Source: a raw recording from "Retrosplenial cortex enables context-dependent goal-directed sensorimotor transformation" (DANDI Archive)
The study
Thirsty head-fixed mice learn to lick for water within 1 s of a 3 ms whisker deflection, but only during one of two background noises, alternating every 20 trials; licking after a 10 ms tone is always rewarded. The authors ask how context changes cortical activity between sensation and movement.

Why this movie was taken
It is one of many widefield sessions, not chosen for what it shows. Awake mouse PB174; jRGECO1a (line inferred), brighter means more neuronal population calcium; single cells are not resolved. One panel: left dorsal cortex through cleared skull, dF/F from -2.6% (black) to +9.1% (white), relative to each pixel's 25th percentile in the clip. Anterior right, lateral up, midline along the bottom. Approximate positions (x from left, y from top, %): whisker S1 (36,42), S2 (34,26), tongue/jaw M1 (74,52), whisker M1/M2 (70,81), retrosplenial (43,90). 200 frames, 0.15 s each (15 raw frames averaged), 0-29.85 s. Brown noise, whisker rewarded: deflection 2.9 s, first lick ~3.4 s, water; no-stimulus trials 11.9 and 23.7 s, no lick response. Other movements are unlisted. Blood volume also alters brightness; no haemodynamic, motion or bleaching correction. The top right corner is outside the brain.

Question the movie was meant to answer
Does cortical fluorescence change around the whisker deflection, licking and no-stimulus trials, and if so where and when?

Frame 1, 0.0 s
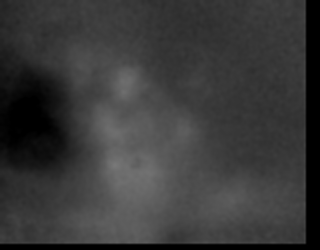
The dorsal cortex of this awake mouse is in a quiet but uneven state, 2.9 s before any scheduled stimulus. A whisker deflection normally reaches barrel cortex (whisker S1) through brainstem and thalamus within tens of milliseconds, then spreads to S2 and whisker M1/M2. Licking additionally engages tongue/jaw M1, and reward and movement often recruit much of the cortex. Because brown noise marks the rewarded context here, the deflection should be worth a lick, and the experiment asks where sensation is turned into that action. jRGECO1a reports summed calcium from many neurons and their processes, and each 0.15 s frame is too coarse to resolve the order of the earliest steps.

Frontal and lateral cortex, including tongue/jaw M1, sits near its own low baseline. Somatosensory cortex is modestly active, about 1-3% above baseline in patches around whisker S1, near S2 and more medially, with a fainter rise near whisker M1/M2. This probably reflects spontaneous activity or small whisker or body movements. A posterior region, probably visual cortex, lies well below its usual level, which could mean a lull in local firing, but a local increase in blood volume absorbing light could also contribute.

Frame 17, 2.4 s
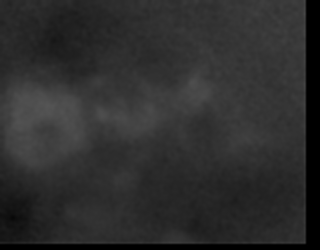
Before any scheduled stimulus, posterior cortex, probably visual, swings from a trough into a brief active episode, while somatosensory cortex quietens. The low patch shrinks over the first 0.8 s. Activity then appears along its lateral side by 1.2 s, fills most of the area by 1.7 s at roughly 2-3% above baseline, and fades to a weak ring by 2.4 s. This looks like a spontaneous wave of local firing, perhaps tied to an unlisted movement or arousal shift. Parts of the region reverse within about 0.4 s, faster than blood volume usually changes, which favours a neuronal lull over the blood-volume explanation for the earlier trough.

The initial somatosensory patches have faded, leaving weak, shifting activity near whisker S1 and further anterior. Retrosplenial cortex is transiently raised, then falls back. Tongue/jaw M1 stays near baseline, so there is no visible licking-related build-up 0.5 s before the deflection, and whisker responses must be judged against this fluctuating background.

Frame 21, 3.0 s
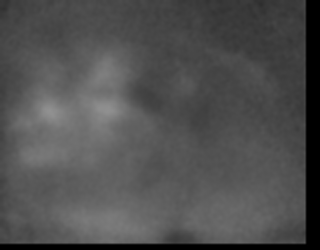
Whisker sensory cortex now responds to the deflection: between 2.9 and 3.0 s, two adjoining foci appear at whisker S1 and S2, with whisker S1 reaching about 4% above baseline. Thalamic input probably excites S1, with S2 driven by both S1 and thalamus, but both areas are up within one frame, so their order is unresolved.

Medial cortex rises in the same step. Retrosplenial cortex had dipped to about -2% at 2.7 s and was already recovering, but now jumps to roughly 2-3%, and whisker M1/M2 becomes broadly active. This fits spread to frontal motor cortex, although its breadth suggests added arousal or movement; blood volume is too slow to explain the jump. Tongue/jaw M1 rises only weakly, like its surroundings, about 0.4 s before the first lick.

The posterior, probably visual, focus is not a whisker response alone, since it rekindled by 2.7 s. A spontaneous patch in or next to tongue/jaw S1 had also grown, and it slips from about 1.5% to 1% while most areas rise. In a delayed-licking task, whisker deflection briefly suppresses orofacial cortex before it becomes active (PMC8285666); the same could be happening here, though ordinary fading is equally possible.

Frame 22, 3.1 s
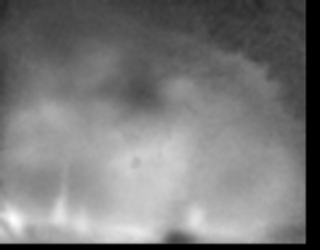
Activity now spreads from the whisker response into much of the dorsal cortex, about 0.25 s before the first lick. The S1 and S2 foci no longer stand out: S2 holds near 3%, while the cortex around S1 rises to match it. The strongest broad activation lies medial and anterior to whisker S1, probably trunk and limb sensorimotor cortex, reaching roughly 6-7% above baseline in one frame.

Tongue/jaw M1 climbs from about 1% to 4-5%, anterolateral motor cortex to about 4% and whisker M1/M2 to about 5%. This could include lick preparation, but so wide a rise more likely combines it with body movement, whisking and arousal. The area outside the brain stays dark, arguing against a lighting change. Sharp spots along the midline and a thin vessel-like line suggest slight brain movement, so the brightest retrosplenial values are not reliable.

A patch just anterior to whisker S1 stays low, so recruitment is uneven, while the patch in or next to tongue/jaw S1 revives to about 4%, as would fit the mouth getting ready to lick.

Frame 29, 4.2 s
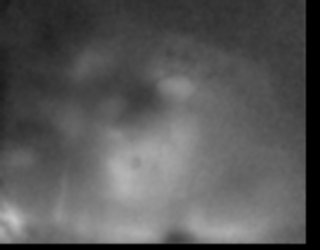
After the first lick, at about 3.4 s, broad cortical activation contracts to trunk and limb sensorimotor cortex and the mouth areas. Posterior and whisker sensory areas fall first, with whisker S1 near its baseline by 3.6 s. Adaptation and inhibition probably end the brief response there, and rising blood volume may deepen the dip. Tongue/jaw M1 instead holds at 4-5% from 3.3 to 3.9 s, then drops to about 2% by 4.2 s. It therefore spans the first half second of licking, but without a distinct focus inside the broad rise.

A distinct focus does form in or next to tongue/jaw S1, strengthening from about 5% at 3.3 s to 6% at 3.9 s and outlasting its surroundings. Tongue contact, water and jaw movement probably drive it; the same spot lights up around licks in another recording from this mouse, including licks after a tone. Its weaker activity before the stimulus means licking cannot be its only driver.

Trunk and limb cortex dips slightly at 3.6 s, climbs to about 9% at 3.9 s, then drops to about 5% by 4.2 s. This second peak suggests postural or limb movement around reward. Signs of brain displacement persist, and a mouse with a calcium-insensitive marker shows swings of about 2% in 0.3 s, so displacement and blood may add to the peak.

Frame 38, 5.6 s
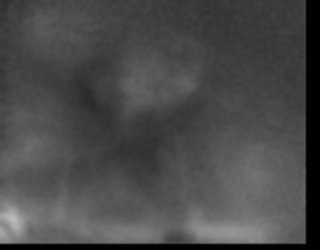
The sustained sensorimotor activation ends abruptly, probably because a bout of licking or body movement stops, though neither is listed here. Trunk and limb cortex holds near 3-4% from 4.5 to 4.8 s, then drops to about 1% by 5.1 s. The focus in or next to tongue/jaw S1 falls from about 3% to 1% in the same 0.3 s, and frontal cortex falls with it, as expected if the tongue and jaw come to rest. The shared drop points to a coordinated loss of firing, although movement and blood can shift even a calcium-insensitive signal by about this much in 0.3 s.

A rounded area covering part of whisker S1 and the cortex just anterior to it reaches about -1% at 5.1 s. Inhibition or reduced whisker input could explain this, with delayed blood-volume absorption contributing. Its anterior part becomes active by 5.4 s, so at least that recovery is probably neuronal.

A different, weaker pattern of about 2% follows. The small tongue/jaw S1 focus gives way to a broader patch reaching back toward whisker S1, while posterolateral cortex, at the auditory area, and anterolateral motor cortex also rise. With no scheduled stimulus, this may be spontaneous activity or renewed facial movement.

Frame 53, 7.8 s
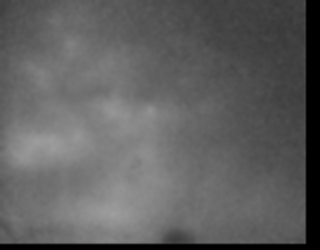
The cortex goes through two more bursts with no scheduled stimulus, split by a brief shutdown of posterior, probably visual, cortex. Trunk and limb cortex climbs from near baseline to 3-4% by 6.0 s, then fades to about 2% by 6.6 s. Midline streaks that suggest brain displacement since the first lick fade over the same interval, so a postural or limb movement is likely.

At 6.3 s posterior cortex plunges to about -2.5%, while trunk and limb cortex and a small focus between whisker S1 and tongue/jaw S1, probably face cortex, stay active. The dip is gone by 6.6 s. So brief and local a loss probably reflects synchronized silence or inhibition, since blood volume recovers more slowly.

After a quiet, patchy phase, posterior and retrosplenial cortex rise by 7.5 s. By 7.8 s activity spans posterior, medial and whisker cortex at about 3-4%, whereas tongue/jaw M1 reaches only 1-2%. Arousal or whisking could drive this. Whisker S1, at about 4%, thus matches its deflection response without a deflection, so amplitude alone cannot identify a sensory response.

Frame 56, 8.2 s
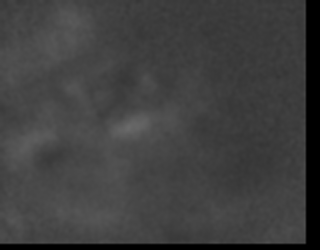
The unprompted burst moves forward and sideways from posterior and medial cortex into whisker and body sensory areas, then collapses. By 8.0 s S2 and whisker S1 stand out as separate foci at about 4-5%, and trunk and limb cortex peaks near 5%, while retrosplenial and posteromedial cortex are already falling. Whisker S1 and S2 thus reproduce the pairing seen after the deflection, at slightly higher amplitude, without a scheduled stimulus, so location cannot identify an evoked response any better than amplitude. Self-generated whisking or spontaneous S1-S2 coupling could explain it. Tongue/jaw M1 declines to about 1% or less, so this burst does not resemble the recruitment around the first lick.

Most areas lose about half their signal by 8.1 s and are near baseline by 8.2 s. This probably reflects a coordinated drop in firing, with jRGECO1a's own decay smoothing it. A small focus anteromedial to whisker S1, possibly limb cortex, outlasts the rest at about 2%, while posterior cortex retains a weak rim beside a slight dip.

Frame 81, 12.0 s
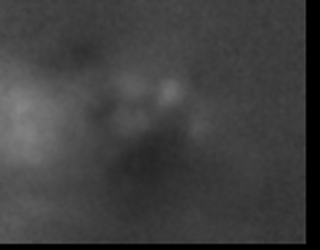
Posterior, probably visual, cortex and trunk and limb cortex mostly take turns being active, broken by one brief whisker and body burst, with little sign of involvement from the lick system. Posterior cortex reaches about 4% at 8.9 s while trunk and limb cortex is low. At 9.3-9.4 s part of it plunges to about -2.5%, and trunk and limb cortex then climbs to nearly 4% by 9.6 s, with whisker S1 and S2 weaker at about 2%. The plunge takes one frame and stays local, which suggests synchronized silence rather than blood volume alone.

At 11.3 s whisker S1 jumps within one frame to about 4%, with S2 near 2% and trunk and limb cortex near 3%, and roughly half is lost by 11.4 s. No deflection is listed, so whisking or spontaneous coupling probably drives it, as at 8.0 s. Posterior cortex then rises from 11.7 s to about 3% at 12.0 s, while trunk and limb cortex drops to about -1%.

The no-stimulus trial began about 0.1 s ago, after that posterior rise had started, so the trial did not cause it. Whisker S1 and S2 lack their paired response and tongue/jaw M1 stays near baseline. A focus beside tongue/jaw S1 is back at about 2% without recorded licking, so it probably reflects spontaneous or facial activity.

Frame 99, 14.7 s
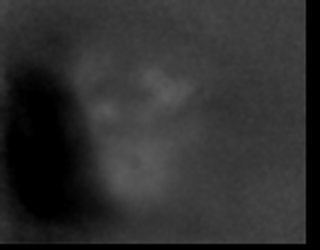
Posterior, probably visual, cortex stays active for about 2 s, then shuts down across its width in a single frame, just after a burst in whisker and body cortex. It holds near 3% until 12.4 s, shrinks to a small focus by 12.9 s while mouth sensory cortex sags to about -1%, then broadens again from 13.8 to 14.3 s. At 14.4 s trunk and limb cortex jumps from below baseline to 2-3% while posterior cortex is still active at 1-2%. By 14.7 s that burst has faded to about 1%, and posterior cortex drops to -2.6% or below from about 1% one frame earlier. So large and local a fall in 0.15 s is too fast for blood volume alone; probably many neurons fall silent together, perhaps as movement or arousal changes. The dark area is bounded and its posterior edge is spared, which weakens a simple shadow explanation.

The no-stimulus trial evokes no prompt paired S1-S2 response, and tongue/jaw M1 stays near baseline, fitting the absence of licking. Whisker S1 forms a clear focus only from 14.1 s, 2.2 s after trial onset, and reaches about 3% at 14.4-14.6 s, with S2 weaker at 2%, so it is probably spontaneous or whisking-related.

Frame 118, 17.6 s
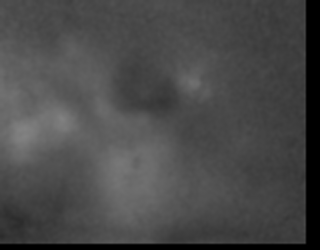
Posterior, probably visual, cortex flickers between silence and partial recovery about three times a second, then becomes active again. It is at or below -2.6% at 14.7, 15.0, 15.3 and 15.6 s, and climbs back to about -0.5 to -1% in each frame between. The alternation is as fast as these 0.15 s frames can show, so the true rhythm could be somewhat different. Medial cortex toward retrosplenial dips in step at 15.0 and 15.3 s, while a face focus anterior to whisker S1 peaks near 3% at 15.3 s. Synchronized cycles of firing and silence would explain this better than slow blood-volume absorption. In other work, alpha-like 3-5 Hz oscillations occur in mouse visual cortex, and 5 Hz bouts appear there together with retrosplenial cortex (PMC12894671). From 15.6 s the last trough lifts gradually and is mostly clear by 16.2 s.

Renewed activity is patchy: it appears at the medial edge by 16.5 s, fills much of the area by 17.1 s, and leaves two foci near 3% at 17.6 s. Meanwhile whisker S1 reaches 2-3% at 16.6 s as trunk and limb cortex dips; whisking could drive this, since no deflection is listed. By 17.6 s trunk and limb cortex is back at 2-3% alongside active posterior cortex, so their alternation is not obligatory. Tongue/jaw M1 shows no distinct focus.

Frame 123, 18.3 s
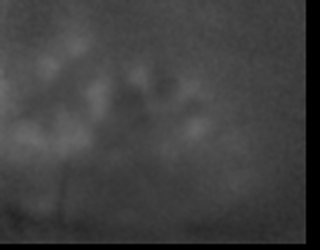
Sensorimotor cortex shuts down abruptly while posterior, probably visual, cortex stays active, so the opposition that had lapsed at 17.6 s returns. Between 17.6 and 17.7 s, trunk and limb cortex falls from about 2-3% to near baseline, the focus beside tongue/jaw S1 disappears as that region falls to about -1%, and posteromedial cortex drops to nearly -2%. The more anterior visual focus instead holds at about 3%, then fades to about 2% by 18.0-18.3 s. Its persistence through the drop argues against dimmer lighting and suggests a coordinated loss of firing elsewhere, perhaps at a posture or arousal change; a vessel-like line hints at slight brain movement.

Activity returns as small foci rather than a wave: two in lateral posterior cortex by 18.0 s, one beside whisker S1 by 18.1 s, and one just behind tongue/jaw M1 at 18.3 s. With no listed stimulus, these are probably spontaneous local ensembles or small facial or forelimb movements. Tongue/jaw M1 itself remains near baseline.

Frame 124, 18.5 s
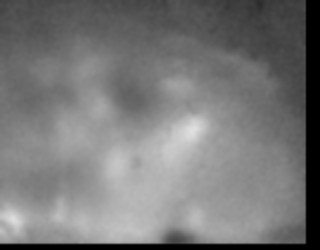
Sensorimotor and frontal cortex erupt together with no scheduled stimulus, probably because the mouse starts a body, limb or mouth movement with an arousal surge. Within one frame, trunk and limb cortex jumps from near baseline to about 5-6%, and the small focus just behind tongue/jaw M1, possibly forelimb cortex, grows from about 2% to 7-8%, extending back toward trunk and limb cortex. That focus was already active at 18.3 s, so it may mark an ensemble recruited early, though an origin there is unproven.

Tongue/jaw M1, tongue/jaw S1 and whisker M1/M2 reach about 4%. Thus the broad motor rise seen before the first lick can recur without a deflection, supporting a movement or arousal contribution there; unlisted licking cannot be excluded. A patch just anterior to whisker S1 again lags, at about 2%. Whisker S1 and S2 reach 3-4%, as after the deflection, but do not stand out from their surroundings as a pair. The rise is too fast for blood volume, and the area outside the brain changes little, but sharp midline bright and dark spots suggest brain displacement, making retrosplenial values unreliable.

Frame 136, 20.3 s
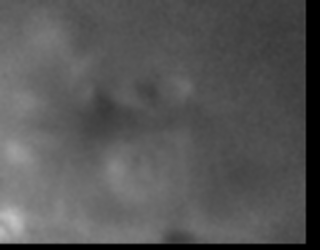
The broad eruption peaks at 18.6 s, then contracts into a prolonged, intense burst in trunk and limb sensorimotor cortex that ends abruptly, probably as a limb or postural movement is made and stops. At the peak tongue/jaw M1 reaches about 5-6% and the focus in or next to tongue/jaw S1 about 7%, at least as high as around the first lick, so unlisted licking or mouth movement probably takes part. Both fall sharply by 18.9 s. Activity behind tongue/jaw M1 forms a crescent with trunk and limb cortex near 6-7% at 18.8 s, then shifts mostly to the latter, which reaches at least 9% from 19.2 to 19.7 s. It drops to about 5% by 20.0 s and 2-3% by 20.3 s; this likely combines lost firing with jRGECO1a decay.

Tongue/jaw M1 holds only about 2% during that plateau and falls to about 1% by 19.8 s, so the trunk and limb burst does not need strong drive there. It closely resembles the 3.9 s peak without a scheduled trial, supporting movement rather than reward alone as the cause of that peak.

Posterior, probably visual, cortex and a focus at the back of S2 peak near 5-7% at 19.2-19.5 s. Whisker S1 and the patch anterior to it remain comparatively low, perhaps through inhibition; later blood-volume absorption may deepen their trough.

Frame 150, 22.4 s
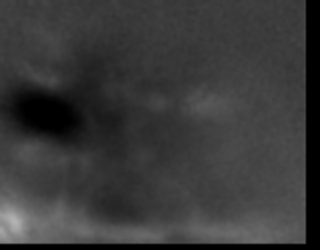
Posterolateral cortex at the auditory area rises first, then trunk and limb sensorimotor cortex fires one more brief burst, before posterior, probably visual, cortex falls silent. The auditory patch reaches nearly 4% at 20.7-21.0 s with no tone listed; spontaneous firing or sounds made by the mouse's own movement could drive it. After part of trunk and limb cortex dips at 21.0 s, activity returns in its posteromedial part by 21.3 s, extends anterolaterally and peaks at about 6-7% at 21.8 s, stopping sharply at the strip beside whisker S1. A vessel-like line and midline streaks suggest brain displacement, so a limb or postural movement is likely. Tongue/jaw M1 rises only to about 2%.

Whisker S1 and nearby cortex sit slightly below baseline, at about -0.4%, at 21.0 s. Blood volume lagging the 19.4 s burst could contribute, but the trough changes shape within 0.3 s, so shifting firing probably does too.

By 22.4 s trunk and limb cortex is near or below baseline, and a bounded posterior area has plunged to at least -2.6%, again suggesting a synchronized pause. Here both regions fall together, so posterior silence does not require sensorimotor activation. Only a weak focus between tongue/jaw S1 and M1 stands out.

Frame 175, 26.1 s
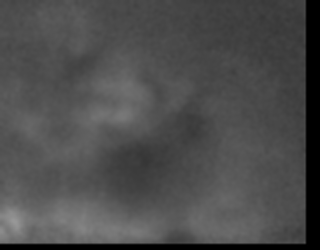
Posterior, probably visual, cortex undergoes its longest deep silence yet, then recovers abruptly and is active again as trunk and limb cortex quietens. From 22.5 to 23.4 s it stays at about -2% or lower, spreading into the back of whisker S1 by 23.0 s, while trunk and limb cortex rises to 1-2%. By 23.6 s only a small anteromedial remnant stays low. Most of the recovery takes a single 0.15 s frame, which favours neurons resuming firing together, although a trough this long leaves room for blood-volume absorption too. Posterior activity reaches about 3% at 24.9 s, then spreads thinly and fades.

This recovery precedes the no-stimulus trial at 23.7 s, so the trial did not start it. At 24.1-24.3 s weak rises of 1-2% spread over whisker, auditory and frontal cortex, with tongue/jaw M1 near 1.5%, far below its 4-5% around the first lick, and no paired S1-S2 foci. A focus beside tongue/jaw S1 reaches about 3% but is gone by 24.5 s, probably spontaneous or facial activity.

Cortex just anterior to whisker S1 brightens at 25.2 s and whisker S1 itself reaches nearly 3% at 25.5 s, widening to an irregular patch of 2-3% by 26.1 s. This slow, late build-up suggests whisking or spontaneous activity.

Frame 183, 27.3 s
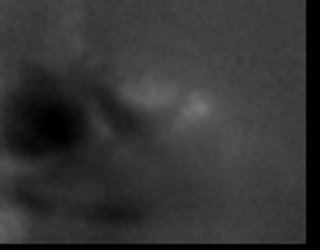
Whisker S1 briefly intensifies, then joins posterior, probably visual, and retrosplenial cortex in an unusually broad shutdown. Its irregular patch narrows to a compact focus near 4% at 26.3 s, shrinks by 26.6 s and is gone by 26.7 s. In that last step trunk and limb cortex rises from near baseline to about 2% as frontal cortex falls, and the midline displacement signs vanish. A small posture change could explain this, and makes the simultaneous retrosplenial drop less reliable.

Between 26.9 and 27.3 s posterior cortex falls from about 1-2% to at least -2.6%, while whisker S1 and part of retrosplenial cortex reach roughly -1 to -2%. Again the speed suggests a synchronized pause, here crossing area borders, with blood volume perhaps deepening it. Face cortex anterior to whisker S1 and a focus in or next to tongue/jaw S1 instead climb to about 2-3%, so silence is not cortex-wide. Facial or mouth movement could drive them, although tongue/jaw M1 reaches only about 1%.

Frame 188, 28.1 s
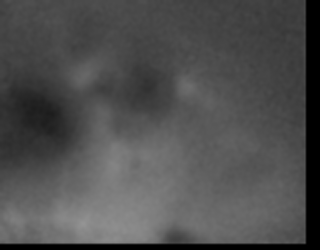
Retrosplenial and posteromedial cortex rebound from their silence and activity extends forward into trunk and limb cortex, while posterior, probably visual, cortex lags. Posterior cortex recovers to about 0 to -1% at 27.4 s, then a compact area is again at or below -2.6% at 27.6-27.8 s, as trunk and limb cortex sinks to about -1%. Such a quick relapse favours repeated synchronized pauses over slow blood-volume absorption, and recalls the faster, more regular flicker at 14.7-15.6 s.

Between 27.8 and 28.1 s, retrosplenial cortex climbs to about 3-4% and trunk and limb cortex reaches 2-3%. Tongue/jaw M1 and whisker M1/M2 rise modestly to about 2%. Renewed movement or arousal could drive this, since no stimulus is listed; a dark midline spot hints at slight brain displacement.

The face activity anterior to whisker S1 instead vanishes, leaving a bounded trough near -1% at 27.9 s, perhaps through local inhibition. The focus in or next to tongue/jaw S1 weakens and shifts laterally, suggesting a change in which neurons are active. Whisker S1 shows no paired response with S2.

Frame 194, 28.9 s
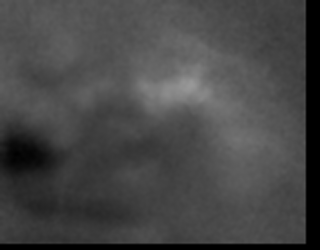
Posterior, probably visual, cortex falls silent again as the medial burst collapses, and activity then builds in the mouth sensory and motor areas. Between 28.1 and 28.2 s, trunk and limb cortex drops from 2-3% to about 1%, retrosplenial cortex loses most of its rise, and much of posterior cortex reaches at least -2.6%. The dark midline spot fades in the same step, so the end of a movement could explain the shared fall and makes midline values less reliable. The silence then contracts to the posterior edge by 28.7 s, consistent with neurons resuming firing from the lateral side, before deepening again at 28.9 s.

From 28.7 s tongue/jaw S1 reactivates, forming a band that reaches tongue/jaw M1 at about 2-3% by 28.8 s. Activity at about 4% then extends backward into the trough in face cortex, perhaps as local inhibition lifts. Mouth or facial movement would link these areas, but no stimulus or licking is listed here.

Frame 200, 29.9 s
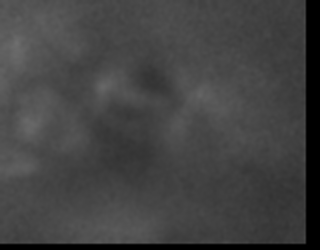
Posterior, probably visual, cortex leaves its silence within about 0.3 s and the clip ends in weak, patchy activity. Its trough nearly clears by 29.1 s and gives way to about 2% by 29.3 s, again fitting neurons resuming firing together. The tongue/jaw band meanwhile narrows to a spot near tongue/jaw S1 and fades, with a small trough opening beside it. Trunk and limb cortex rises to about 1-2% at 29.4 s as frontal cortex falls, then most areas sag by 29.6 s. A smaller posterior trough at 29.7 s is gone by 29.9 s, while a patch around whisker S1 shrinks to a small focus. With no listed stimulus, this is probably spontaneous firing or whisking.

Overall, the deflection gave a paired S1-S2 response followed by broad recruitment spanning the first lick, and the no-stimulus trials gave neither. Yet S1-S2 pairs arose unprompted at 8.0 and 11.3 s, and a broad rise including the mouth areas at 18.5 s, so one trial cannot separate sensory, lick-related and movement-related activity.

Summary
Dorsal cortex in this awake mouse never rests at a steady baseline. Local groups of neurons fire and fall silent within tenths of a second, and jRGECO1a reports their summed calcium. The whisker pathway, through brainstem and thalamus, adds its response to this background. At 3.0 s, just after the deflection, whisker S1 and S2 rose as paired foci, with medial cortex rising too. By 3.1 s activity had spread widely, including tongue/jaw M1 at 4-5%, before the first lick near 3.4 s. A focus in or next to tongue/jaw S1 then strengthened to about 6%, and trunk and limb cortex peaked near 9%, both at 3.9 s; this activity ended by 5.1 s.

Unprompted bursts followed at 5.7-6.6, 7.5-8.2, 9.5-9.9, 11.3, 14.4-14.6, 18.5-20.3 and 21.3-22.0 s, probably linked to movement, whisking or arousal. The one at 18.5 s also recruited the mouth areas as strongly as the first lick did. Posterior, probably visual, cortex repeatedly fell silent and recovered, as at 6.3, 22.5-23.4 and 27.3 s, and flickered about three times a second at 14.7-15.6 s. It often, but not always, opposed trunk and limb cortex. The clip ended with weak, patchy activity.

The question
Partly. After the deflection, whisker S1, S2, retrosplenial cortex and whisker M1/M2 rise by 3.0 s, and tongue/jaw M1 follows strongly at 3.1 s. Around licking, tongue/jaw M1 stays at 4-5% from 3.3 to 3.9 s, then falls to about 2% by 4.2 s, and a distinct focus in or next to tongue/jaw S1 outlasts it. After the no-stimulus trials, S1 and S2 show no prompt paired response; tongue/jaw M1 stays near baseline after the first and reaches only about 1.5% after the second (24.2 s). The posterior rise at 12.0 s and the recovery at 23.6 s both began before their trial.

One deflection cannot separate sensation, lick preparation and body movement: similar patterns arise unprompted at 8.0, 11.3 and 18.5 s. Frames are too coarse to order S1 and S2, retrosplenial values may include brain displacement, and context cannot be tested because only brown noise is present.

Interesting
1. Posterior cortex drops to -2.6% or below at 14.7, 15.0, 15.3 and 15.6 s and partly recovers in each frame between. This could be a roughly 3 Hz cycle of synchronized firing and silence; in other work, alpha-like 3-5 Hz oscillations occur in mouse visual cortex (PMC12894671). I am fairly confident that it is neuronal, because it is local and fast, but not of its rate or cause, since it lies at the sampling limit. The unaveraged frames, electrode recordings and pupil tracking would test it.

2. Trunk and limb cortex reaches about 9% or more both after the first lick (3.9 s) and without a trial (19.2-19.7 s). The shared peak may reflect posture or limb movement rather than reward. I am moderately confident, because displacement signs accompany both, though displacement and blood may add to the signal. Body video or paw sensors, haemodynamic correction and a regression model separating movement from reward would test it.

3. S1 and S2 light up together unprompted at 8.0 s, and more weakly in S2 at 11.3 s, resembling the evoked pair. Self-generated whisking or spontaneous S1-S2 coupling could explain it. My confidence is low, from two episodes. High-speed whisker video, faster imaging and silencing S1 during such episodes would separate these explanations.

